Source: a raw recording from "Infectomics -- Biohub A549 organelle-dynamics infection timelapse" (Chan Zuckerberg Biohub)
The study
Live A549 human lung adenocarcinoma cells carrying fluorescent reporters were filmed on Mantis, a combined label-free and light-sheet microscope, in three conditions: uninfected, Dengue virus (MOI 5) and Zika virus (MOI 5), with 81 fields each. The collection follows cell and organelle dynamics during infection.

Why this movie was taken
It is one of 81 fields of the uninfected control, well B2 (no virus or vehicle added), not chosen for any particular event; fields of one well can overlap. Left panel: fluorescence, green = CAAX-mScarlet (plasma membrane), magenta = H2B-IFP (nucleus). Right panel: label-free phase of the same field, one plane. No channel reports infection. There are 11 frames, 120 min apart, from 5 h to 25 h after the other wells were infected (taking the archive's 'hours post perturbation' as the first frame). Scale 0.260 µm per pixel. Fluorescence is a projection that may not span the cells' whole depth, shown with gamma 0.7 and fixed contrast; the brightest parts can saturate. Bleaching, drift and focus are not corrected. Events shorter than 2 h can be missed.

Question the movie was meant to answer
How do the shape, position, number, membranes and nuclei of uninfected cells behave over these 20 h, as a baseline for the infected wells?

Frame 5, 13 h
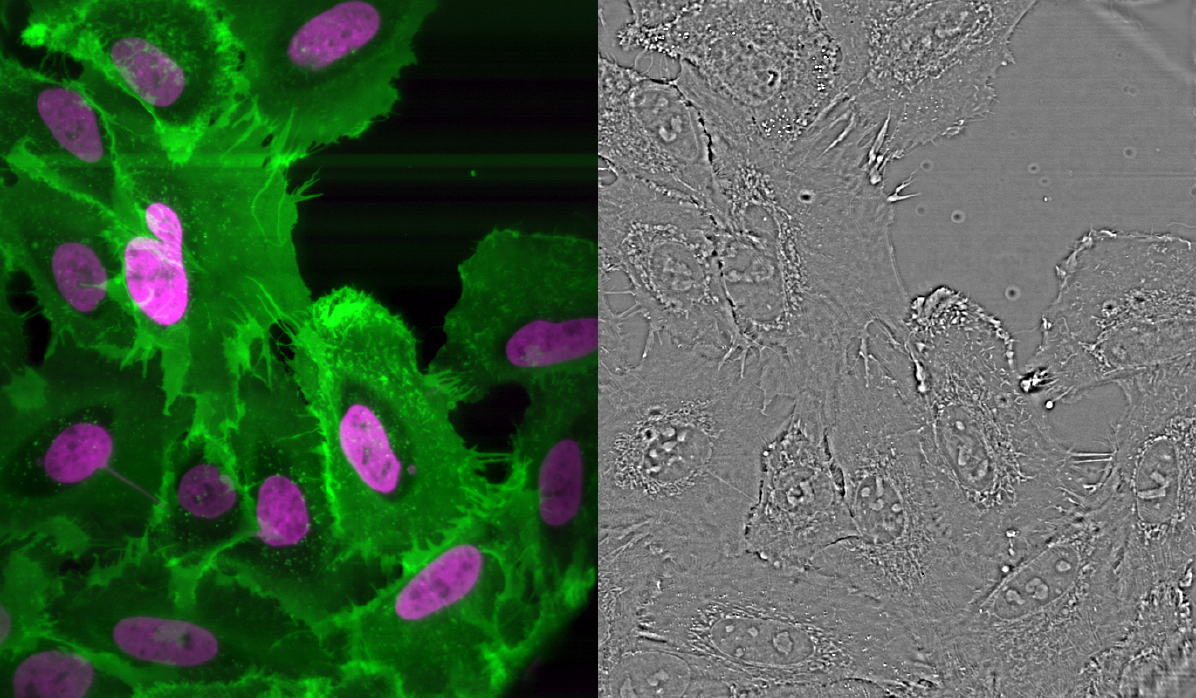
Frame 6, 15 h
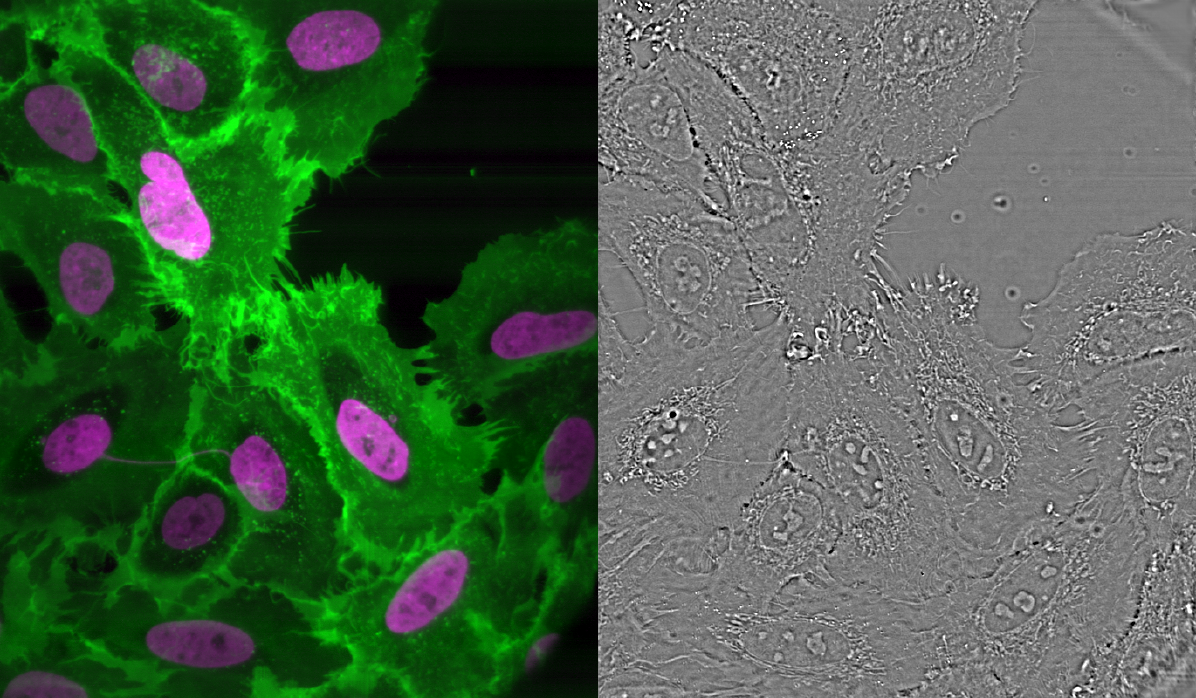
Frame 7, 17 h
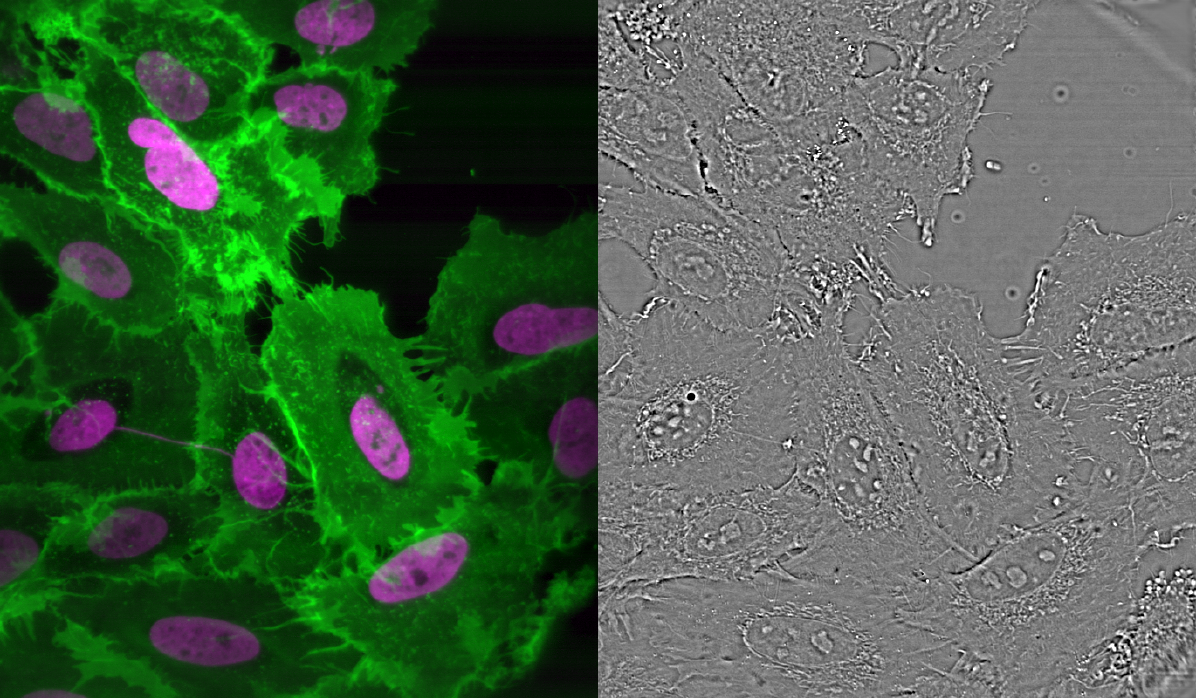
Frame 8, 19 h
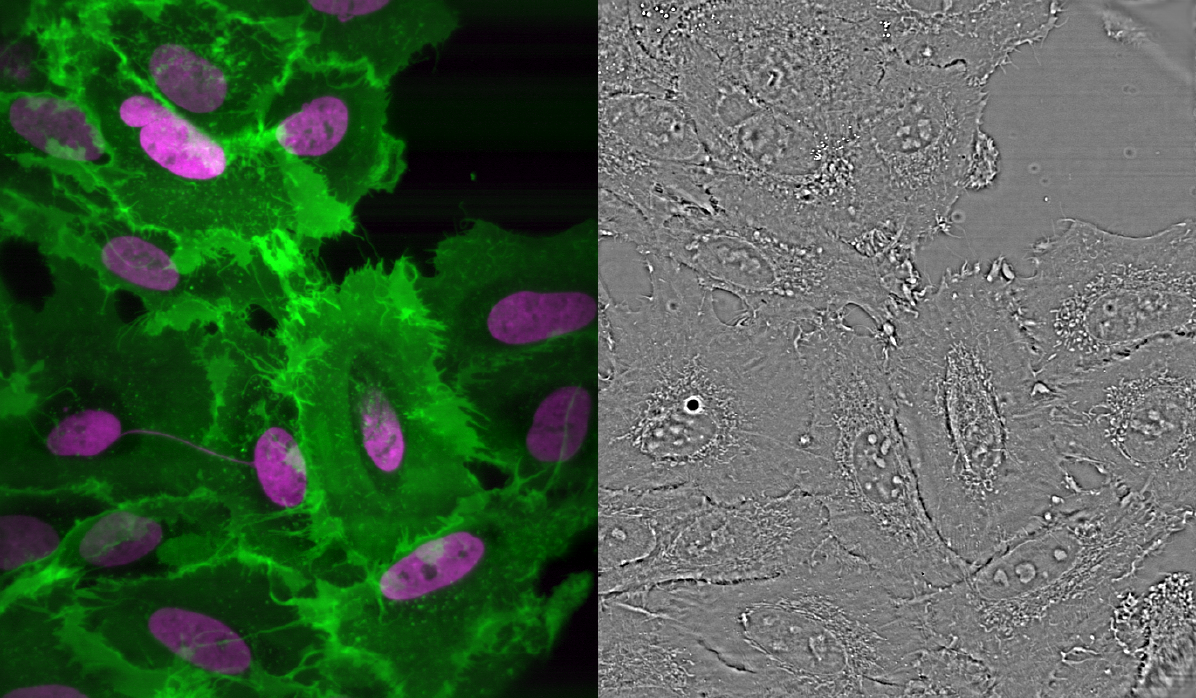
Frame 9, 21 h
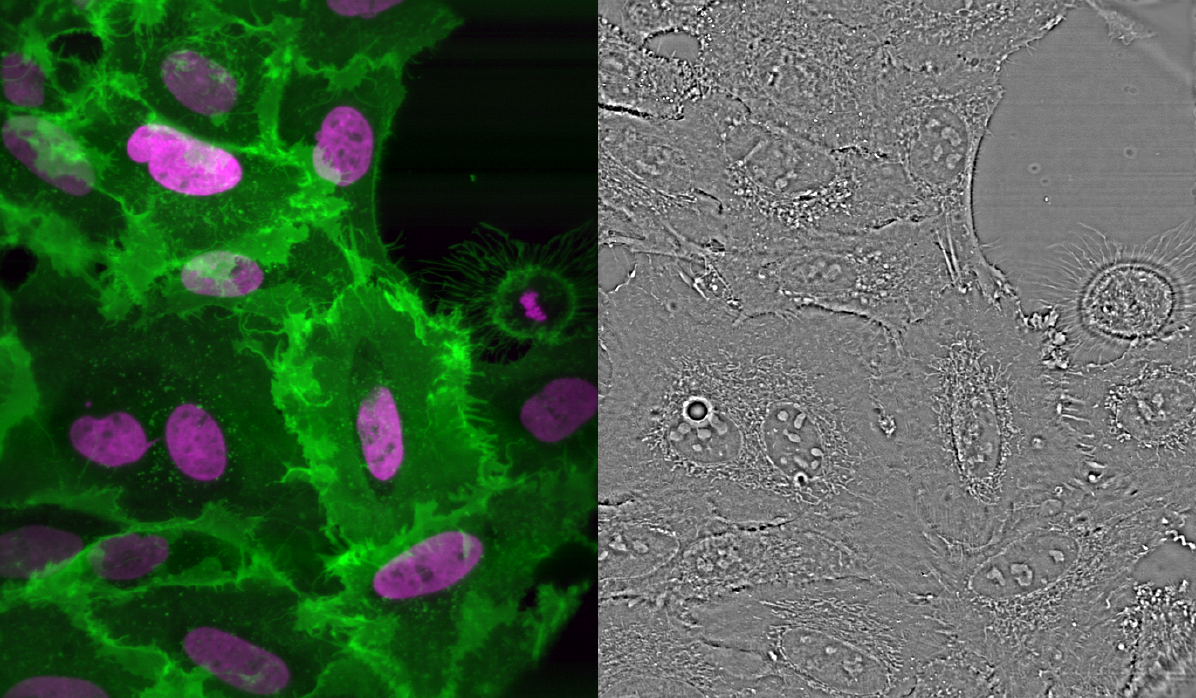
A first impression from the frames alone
A single vacuole-like body enlarges over about 10 h and deforms the adjacent nucleus. Seen: a small body first distinguishable at 13-15 h grows from about 1.5 µm at 15 h to 4 µm at 21 h and 7-8 µm at 25 h, while the nucleus next to it becomes dented and then crescent-shaped. It starts before the cells appear to merge. Inference: continued growth to this size suggests fluid influx, endolysosomal swelling or repeated vesicle fusion. Because its cell also carries the bridge and an H2B speck, a stress link is possible but untested. An engulfed neighbour or a lipid droplet remains possible.

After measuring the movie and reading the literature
Growing fluid bubble dents a cell's nucleus
In one untreated human lung cancer cell, a single clear round compartment beside the nucleus grew from about 2 to nearly 9 micrometres across in eight hours while the nucleus next to it became crescent-shaped.

Two limits come first. This is one body in one cell, and no test of its contents, membrane or depth can be run on this file.

Within those limits the observation holds. In an uninfected A549 cell a dark disc about 2 µm wide lies at the nuclear rim at 15-17 h, then measures 2.9, 5.2, 6.9 and 8.7 µm at 19, 21, 23 and 25 h. Measurable growth spans about 8 h, not 10: the 13 h body is poorly formed, sits elsewhere on the nucleus and may be a different one.

It is unlikely to be an artefact. Optical dust beside it stays fixed in all 11 frames while the body moves, and neighbouring structures remain sharp. A second channel agrees: histone signal inside the disc is low and a dent appears at the same place. With a body already beside it, the nucleus shows no dent there through 19 h; a 1.0 µm dent is centred on the body at 21 h and deepens to a crescent by 25 h. Late depths are inflated because two nuclei touch, and the projection may not cover the whole depth.

The optical sign is opposite to that of dense nucleoli, and there is no resolved CAAX rim, unlike a cell-in-cell-like arrangement in the Zika movie. I read it as a swelling fluid vacuole (inference), most likely endolysosomal or macropinocytic, with a dilated nuclear-envelope or ER space not excluded. That the vacuole makes the dent is likely but not shown: in the other five movies 143 of 528 nucleus observations have dents above 1 µm without such a body being recognised.

The cell is one of two daughters joined by a chromatin bridge. The steepest fold growth, 19-21 h, coincides with loss of the long bridge and of the membrane line between them, but the body was present earlier, and a binucleate cell elsewhere has none. The stress link stays untested.

No similar large vacuole was seen in 0 of 5 other movies, but this rests on eye review of three frames each and a detector that implants showed to be blind at 6.2 and 7.6-7.8 µm. Rarity is not established.

There is no source paper. Spontaneous vacuolization, drug-swollen A549 endolysosomes, giant unilocular vacuoles and nuclear-associated vacuoles with indentation are published. What is left is a size curve for one untreated cell, useful mainly as a caution: one vacuolated, dented nucleus in an infected well need not be viral.

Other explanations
1. Lipid droplet (about 4%): would be expected bright like nucleoli; this is dark. The phase panel is processed and one plane, so sign is not an absolute index.
2. Engulfed neighbour or apoptotic body (about 3%): expected texture, H2B or CAAX rim; none. A cell-in-cell-like arrangement in the Zika movie does show a strong CAAX rim. A degraded, emptied one is not excluded.
3. Material above the cell, or constant size with changing focus (about 3%): contradicted by low H2B inside, the co-located dent and steady focus. No z-stack, so not directly refuted.
4. Dilated nuclear-envelope or ER space (about 20%, a subtype of vacuole): contact with the nucleus, no CAAX rim; published nuclear-associated vacuoles show the same dent. Not excluded.
5. Nuclear reshaping first, the vacuole filling the dent (about 15%): supported by frequent dents without vacuoles and by bridge loss and nuclear approach in the same 19-21 h interval; against, dent centre follows the body in F9-11.
6. Light or reporter stress: untested; absence in five alike movies is weak evidence given the detector limits.
7. Result of bridge or binucleation: steepest fold growth coincides with loss of the long bridge and of the membrane line, but the body was there before, and a binucleate cell in B2_004007 has none in F7-11. Undecided.

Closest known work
Nearest: PMC7917763 (opened): plant extract plus light gives a large nuclear-associated vacuole; nuclear indentation shown in U2OS, clear zones also in A549. Same: large perinuclear vacuole with a nuclear dent. Differs: induced; untreated cells had none; called rarely observed in animal cells. Left as new: only an hour-scale size curve of one such vacuole in one untreated cell.
PMC10803372 (opened): PIKfyve/p38 inhibitors swell endolysosomes in A549 and others; under 3% of DMSO cells vacuolated at 24 h, so background vacuolation is not excluded. Differs: drug, many vacuoles.
PMC11542918 (opened): giant unilocular vacuole in detached, actin-disrupted MCF-10A with H2B and membrane time-lapse; forms by merging; adherent cells did not form it.
PMC5342458 (opened): review; vacuolization of animal cells develops spontaneously or after agents.
PMC9267113 (opened): Jaspine B vacuolation and methuosis in A549.
PMC8610251 (opened): lysosome coalescence with total lysosome volume unchanged.
PMC7563411 (not opened, abstract): entosis, crescent nucleus around an inner cell.

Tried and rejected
Dust: rejected, fixed at (59,412) in 11 of 11 frames while the body moves. Defocus: no dip in fine texture. Edge definition: two agree within about 0.3 µm. CAAX rim: none resolved. Sister nucleus: a small dark-centred body touches it at 21 h only, not seen growing. Detector as a frequency estimate: dropped after implants showed blind size ranges. Small-template counts: dropped, dust dominates; two compact discs (main F2, B2_007004 F8) were each seen in one frame only. Dent as a specific sign of a vacuole: rejected, 143 of 528 other observations exceed 1 µm. Raw solidity in F5-7: misleading because the bridge and speck enter the mask (a check vs 34).
Could data processing produce it? The fluorescence projection may not span the cell, so low H2B inside could miss chromatin above or below; phase filtering sets the grey plateau and rim. Neither predicts a disc growing from 2 to 9 µm with a co-located dent in a separate channel.

